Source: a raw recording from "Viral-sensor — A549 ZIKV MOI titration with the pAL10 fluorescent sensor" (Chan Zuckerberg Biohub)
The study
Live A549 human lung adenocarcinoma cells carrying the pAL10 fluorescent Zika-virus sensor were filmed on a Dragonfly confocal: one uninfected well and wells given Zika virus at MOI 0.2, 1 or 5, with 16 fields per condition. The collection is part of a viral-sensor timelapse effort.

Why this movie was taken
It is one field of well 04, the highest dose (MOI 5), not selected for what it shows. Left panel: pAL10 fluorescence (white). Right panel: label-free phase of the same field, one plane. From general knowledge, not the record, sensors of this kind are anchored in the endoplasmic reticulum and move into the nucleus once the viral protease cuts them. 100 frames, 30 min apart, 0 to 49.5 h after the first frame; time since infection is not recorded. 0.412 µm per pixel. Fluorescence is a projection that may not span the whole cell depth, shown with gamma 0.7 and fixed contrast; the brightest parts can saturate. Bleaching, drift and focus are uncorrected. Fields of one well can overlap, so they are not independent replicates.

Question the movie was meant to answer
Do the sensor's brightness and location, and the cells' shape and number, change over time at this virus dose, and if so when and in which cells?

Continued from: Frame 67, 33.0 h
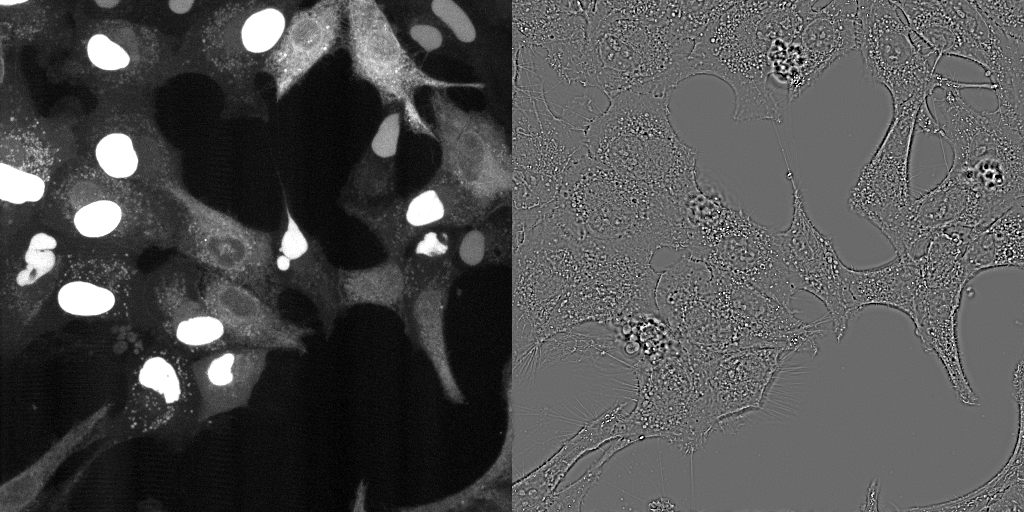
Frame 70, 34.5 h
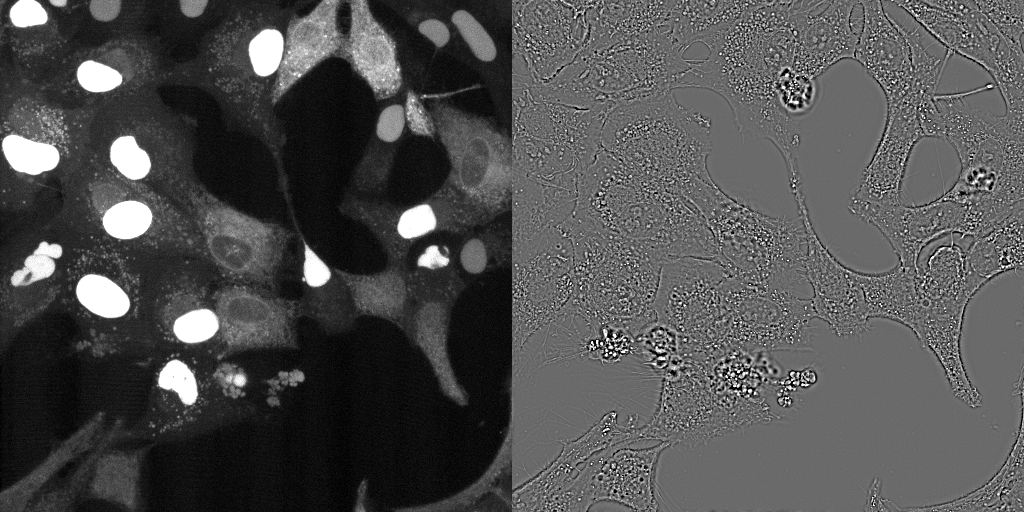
The notched-nucleus A549 cell dies, so the cytoplasmic brightening and retraction at 33.0 h were more likely early loss of nuclear integrity than simple thickening. By 33.5 h its bright nucleus is gone, leaving faint vesicle-like bodies and a rounded refractile mass; by 34.5 h this is blebbed clusters, one holding a small bright remnant. With the 32.5 h death, this makes release of nuclear pAL10 into a retracting cell, then fragmentation, a plausible apoptotic sequence. Its neighbour, whose sensor haze fills a similar nuclear concavity, stays attached, so that compartment does not set when a cell dies.

The invading cell's small bright body shrinks against the nucleus and is nearly gone by 34.5 h while the nucleus becomes a smooth drop. It was probably a nuclear bleb reabsorbed as squeezing eased, rather than the fragment I suggested.

Both central daughters spread with rimmed, uncleaved nuclei. A bright holdout near the opposite island draws back, leaving its side arm almost cut off as a sensor-rich piece without a visible nucleus.

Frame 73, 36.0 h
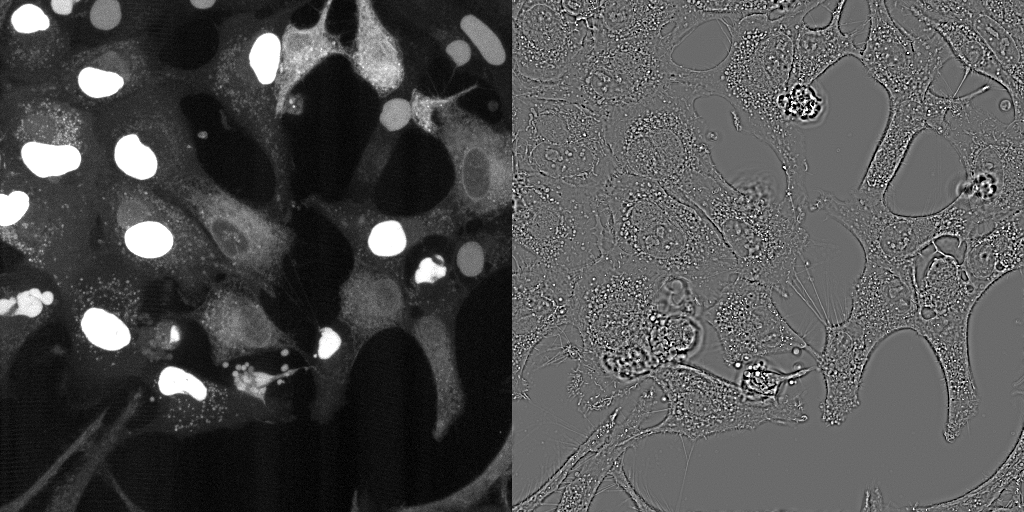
Another strongly pAL10-positive A549 cell dies, and this one goes quickly. The cell beside the lower daughter is attached with an intact bright nucleus and adjoining sensor haze at 35.5 h; by 36.0 h only faint vesicles and a small bright wedge remain among rounded blebs. Apoptosis is likely, but no stage with sensor filling the cell body was caught, so either that stage fits between frames or the route differs. The earlier dead neighbour changes from a vesicle-ringed bright core at 35.0 h into a star-shaped remnant, probably held out by its remaining attachments.

The invading cell finishes crossing. Its long tail disappears by 36.0 h, retraction fibres fan behind it and its nucleus becomes compact, as expected once squeezing ends. A positive cell of the opposite island advances toward the first island behind a small lamella, its nucleus following.

The upper daughter stays uncleaved; the lower daughter's nuclear rim fades, which is not yet a clear switch. The sensor-rich side arm persists and branches, still without a visible nucleus.

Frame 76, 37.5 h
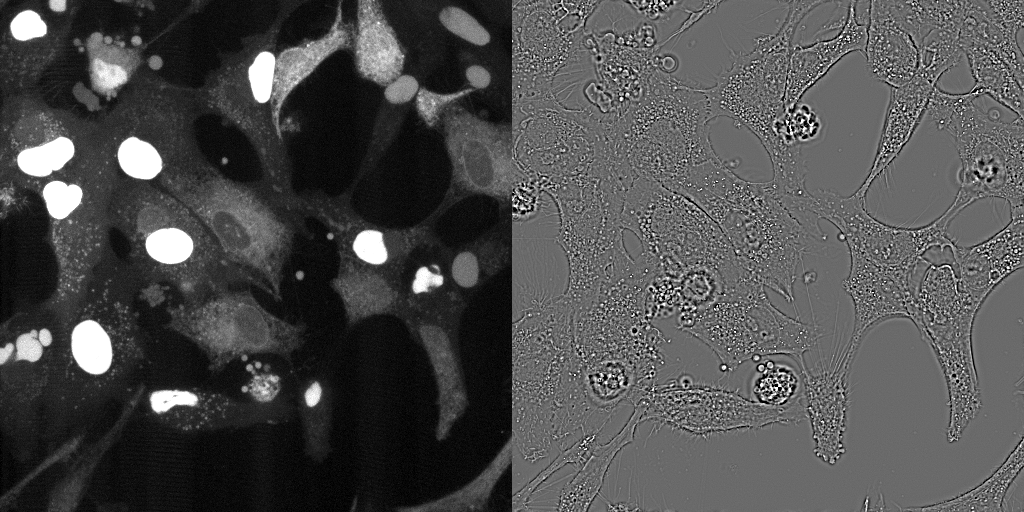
Two more pAL10-positive A549 cells die in the upper part of the first island, one after the other and side by side. The first, with a moderately bright, round nucleus, is flat and intact at 36.0 h and a cluster of dim fragments and refractile blebs by 36.5 h. Its strongly positive neighbour follows with its steps resolved. At 36.5 h that nucleus is still bright and smooth; by 37.0 h it is smaller and angular while the cell body has retracted and blebbed; by 37.5 h sensor fills the shrunken body around a brighter remnant, with vesicles outside. Contraction and nuclear shrinkage therefore precede visible release of sensor here, which fits apoptotic execution better than an initial nuclear leak, although no death marker confirms it. The moderate nucleus went first, so intensity again does not set the order.

Older corpses break down further: the bright wedge beside the lower daughter is gone by 37.0 h, and the star-shaped remnant loses its last process and rounds into a granular body, supporting residual adhesion as what held it out.

The lower daughter's nucleus is dim and rimmed again, so its fading rim at 36.0 h was not a switch. A positive cell, probably the one that crossed, pulls away from the opposite island on thin strands.

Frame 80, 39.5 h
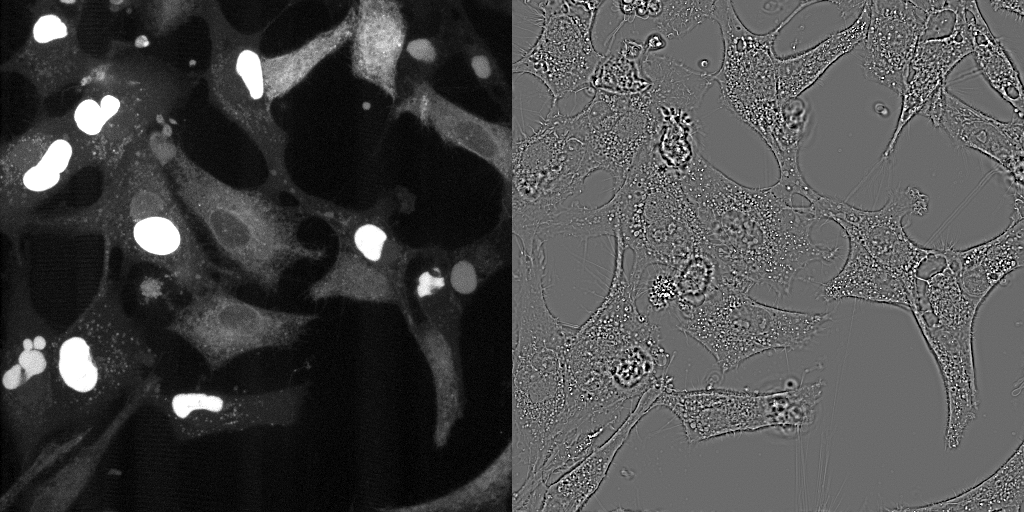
Another strongly pAL10-positive A549 cell dies, but in a different order from the last. At 38.0 h its nucleus is still oval and the cell still flat, yet sensor haze brightens its cytoplasm. By 38.5 h only dim vesicles and one small bright remnant are left among refractile blebs, which scatter and then compact into a granular body. Nuclear leakage probably came before contraction here, so the contraction-first order I described at 37.5 h is not general. The earlier upper corpse condenses at 38.0 h and then loses most of its sensor, probably by leakage or breakdown.

The neighbouring positive cell with the heart-shaped nucleus moves up beside the vacated site from 38.5 h. Its nuclear cleft deepens and its rear thins to a strand beside a larger gap, suggesting that the death released tension or space, though it was already motile. The drop-nucleus cell extends a club-ended lamella and crawls out of view by 39.5 h, leaving fibres; that loss is migration. Both daughters remain rimmed and uncleaved.

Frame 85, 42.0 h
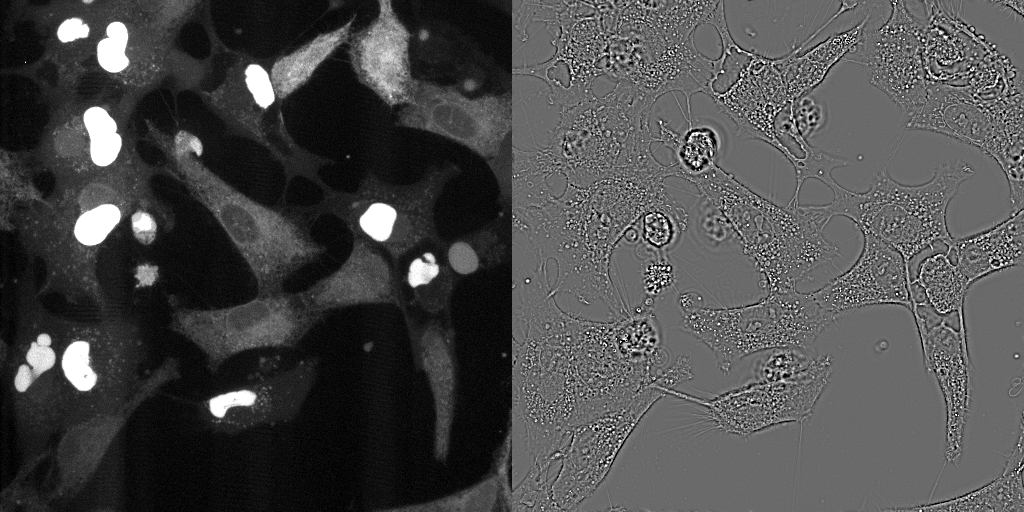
The positive cell between the two daughters withdraws, and the daughters hold the gap it leaves without switching. Its cytoplasm pulls back from 40.0 h, leaving thin strands, while its pAL10-filled nucleus and adjoining sensor haze stay intact, so this is retraction, not death. The upper daughter narrows into a spindle, probably under tension from its remaining attachments, and the lower one meets an opposite-island cell by 41.5 h. Both nuclei remain dim and rimmed.

Two corpses beside the gap become compact and round, and a bright core appears in one at 41.0 h and a bright crescent in the other by 42.0 h. New sensor in dead cells is unlikely; condensation, or remnants settling into the imaged depth as the underlying cell left, would explain it better.

In the upper opposite island, two neighbouring positive cells contract together. Their nuclear cross-sections shrink stepwise after 40.0 h, one from about 60 to 6 square micrometres by 42.0 h, while the cell bodies fold, round up and begin to bleb. Nuclear shrinkage would suggest early apoptosis, but nuclei lifting out of the imaged depth as the cells thicken would look similar. A strongly positive cell nearby extends a new arm by 42.0 h.

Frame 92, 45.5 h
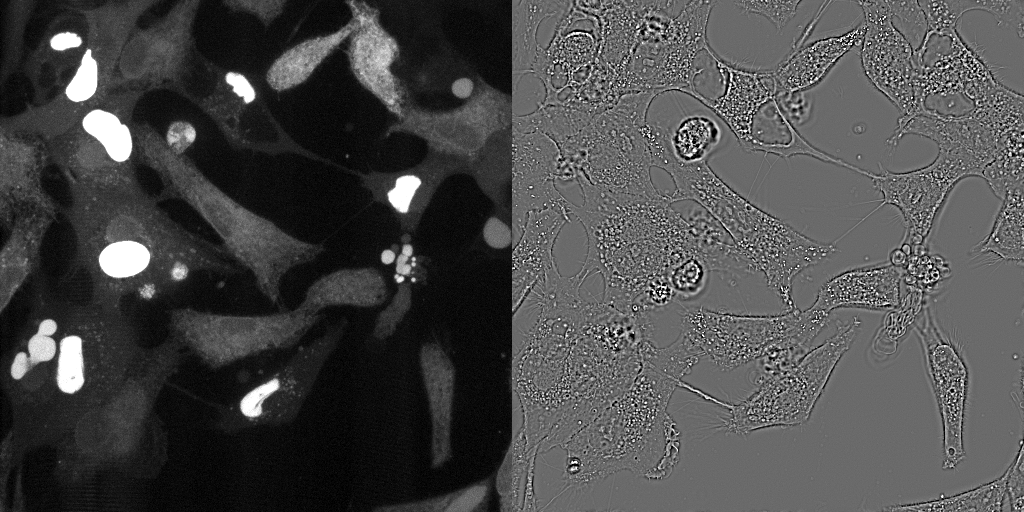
Another strongly pAL10-positive A549 cell dies, in the opposite island, and its loss releases the cells around it. Its patchy nucleus persists in an attached cell through 44.5 h, but by 45.0 h only specks and dark vesicles remain among refractile blebs, so apoptosis is likely. The neighbouring cell shortens and the spindle below separates, probably because shared attachments failed. The blebs look brighter at 45.5 h; sensor redistribution or settling into the imaged depth is likelier than new synthesis. The adjacent positive cell survives.

Higher in that island, one of the two contracted cells recovers. Its surface blebs at 42.5 to 43.0 h, then the outline smooths and re-spreads by 44.0 h as its nuclear cross-section grows again, from about 12 to 46 square micrometres by 44.5 h. The other nucleus's signal is lost by 43.0 h, so that cell may have died. Blebbing and a small nucleus are again not a point of no return.

In the first island, a positive cell advances into the gap behind a thin process, reaching the upper daughter by about 44.5 h. Its nucleus stays paired with its sensor haze, as expected for a stable perinuclear compartment.

Both daughters lose nuclear-rim contrast by 45.5 h, but neither nucleus outshines its cytoplasm. Early cleavage is possible; a similar fading reversed before.

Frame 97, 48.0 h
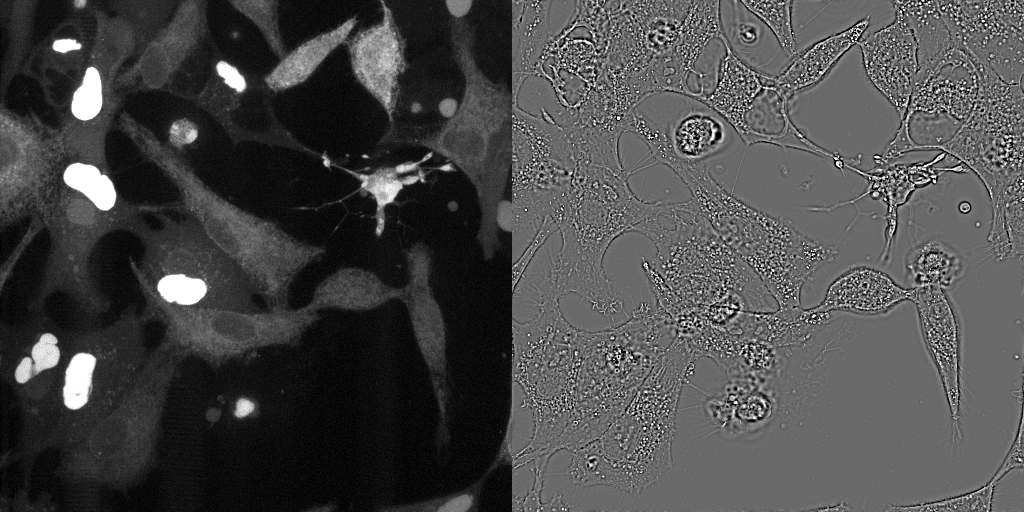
Two more strongly pAL10-positive A549 cells die, by different visible routes. In the opposite island, the survivor at 45.5 h contracts by 46.0 h, with a small, still-bright nucleus among blebs. By 46.5 h only faint vesicles remain, and its neighbour on the far side has been released. From 47.0 h the remnant brightens and by 47.5 h it sprouts branched spikes. These could be late apoptotic protrusions or blebs stretched along remaining attachments; genuine re-spreading is less likely without an intact nucleus.

The cell below the lower daughter leaks first: at 47.5 h its nucleus dims as sensor fills a still-spread body, and by 48.0 h it is refractile blebs around one bright remnant. Loss of nuclear retention therefore preceded contraction again.

Both daughters are clearly dim-nucleated and rimmed again, so the fading at 45.5 h was not a switch. The positive cell between them advances, its nucleus becoming scalloped from 47.5 h, while the detached spindle cell reconnects to its neighbour.

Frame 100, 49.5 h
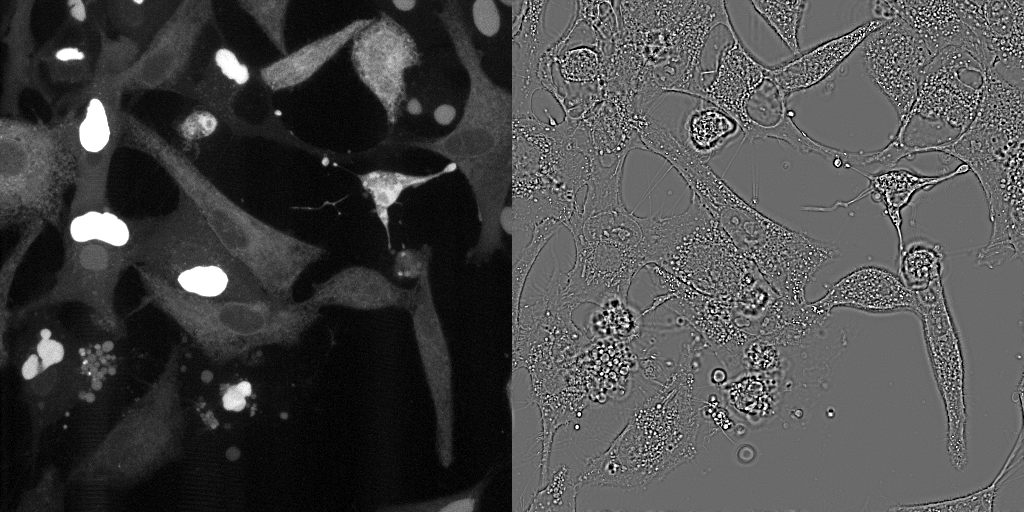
Another strongly pAL10-positive A549 cell dies in the first island, giving the clearest leak-first sequence yet. At 48.5 h its oblong nucleus still holds the sensor; by 49.0 h sensor floods a flat, spread cell and the nucleus is only slightly brighter; by 49.5 h it is a cluster of dim vesicles and refractile blebs. The nuclear barrier therefore failed while the plasma membrane still retained the sensor, and contraction followed. Caspase damage to nuclear pores or lamina could do this, but no death marker tests it. The lobed-nucleus neighbour survives.

The positive cell between the daughters regains a smooth nucleus, so its scalloping was reversible. Another positive nucleus curves around its round sensor haze, consistent with a compartment that indents it.

The spiky remnant loses its finer branches and becomes three smooth processes, probably strands held by remaining attachments. Both daughters end rimmed and largely uncleaved, so infection remains uneven even at this dose.

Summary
Uncut pAL10 marks the ER and rims dim nuclei; viral protease should free its fluorescent part to enter the nucleus. At 0 h these A549 cells look healthy and uncleaved, and several divide by 6 h. The first interphase nuclei fill at about 10–12 h. Switching then spreads cell by cell, and positive nuclei brighten as their cytoplasmic meshwork fades; the number of strongly filled nuclei in view levels off at about 12–13 from 27 to 36 h. Uncleaved cells divide around 20–25 h and re-form dim nuclei, so mitosis alone does not mimic the switch. A weakly positive cell also divides at 18–20.5 h.

Cleaved cells keep crawling: they help close a gap by 29 h and cross between islands at 30–36 h. Probable deaths begin at 17 h and recur, especially after 30 h, with about thirteen by 49.5 h. They involve nuclear-positive cells, but intensity does not set their timing, and blebbing cells recovered by 20.5 h and by 44 h. A central holdout divides at 31–32 h, and both daughters stay rimmed to the end.

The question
Largely answered for location, partly for the rest. Rimmed, dim nuclei at 0 h become bright in some cells from 10–12 h and in many by 22–37.5 h, while holdouts remain at 49.5 h. Two fields of an uninfected well showed no strongly filled nuclei at any sampled time through 49.5 h, although their cells also divided and carried puncta, so the switch goes with infection. A second field of this well switched at similar times, and one MOI 1 field showed fewer filled nuclei (at most about 6, against 13 here), which suggests a dose effect but is one field in a denser culture. Saturation prevents measuring how bright the strongest nuclei become. Shape changes too: retraction, blebbing and fragmentation are seen at 17, 22.5, 30, 32.5–38.5 and 45–49.5 h, mainly after cleavage, although migration and mitosis also reshape cells. Number is unresolved: division and migration add cells, death and exit remove them, and total cells were not tracked.

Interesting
1. Sensor often leaves the nucleus before the cell contracts (38.0, 47.5 and 49.0 h), but one cell contracted first (37.0 h). Nuclear-barrier failure could be an early death step; in other cells the Zika protease itself alters nucleoporins (PMC7354628), so pores may already be weakened. Confidence is moderate for the order and low for mechanism. Test with a caspase reporter, an inert nuclear protein, membrane-integrity dye, caspase inhibitor and faster imaging.

2. A rounded sensor haze about 10 micrometres across sits in the concavity of some cleaved nuclei, persists for hours and travels with one nucleus (30.5–49.5 h). Its size fits the perinuclear compartments of concentrated ER, rich in viral proteins and dsRNA, seen in other Zika-infected cells (50–300 square micrometres, PMC10754076), though crowded ER alone is possible. Confidence is high that it persists, moderate on identity. Test with dsRNA, NS3 and ER staining, then correlative electron microscopy.

3. One lineage stays uncleaved beside positive cells, through division and to 49.5 h. It may have escaped infection, restricted replication or responded to interferon, which strongly restricts Zika in A549 cells (PMC7290589). Confidence is high for lack of a clear switch, low for cause. Test by tracking cells, then staining viral RNA, envelope protein and interferon-stimulated genes, with JAK inhibition.

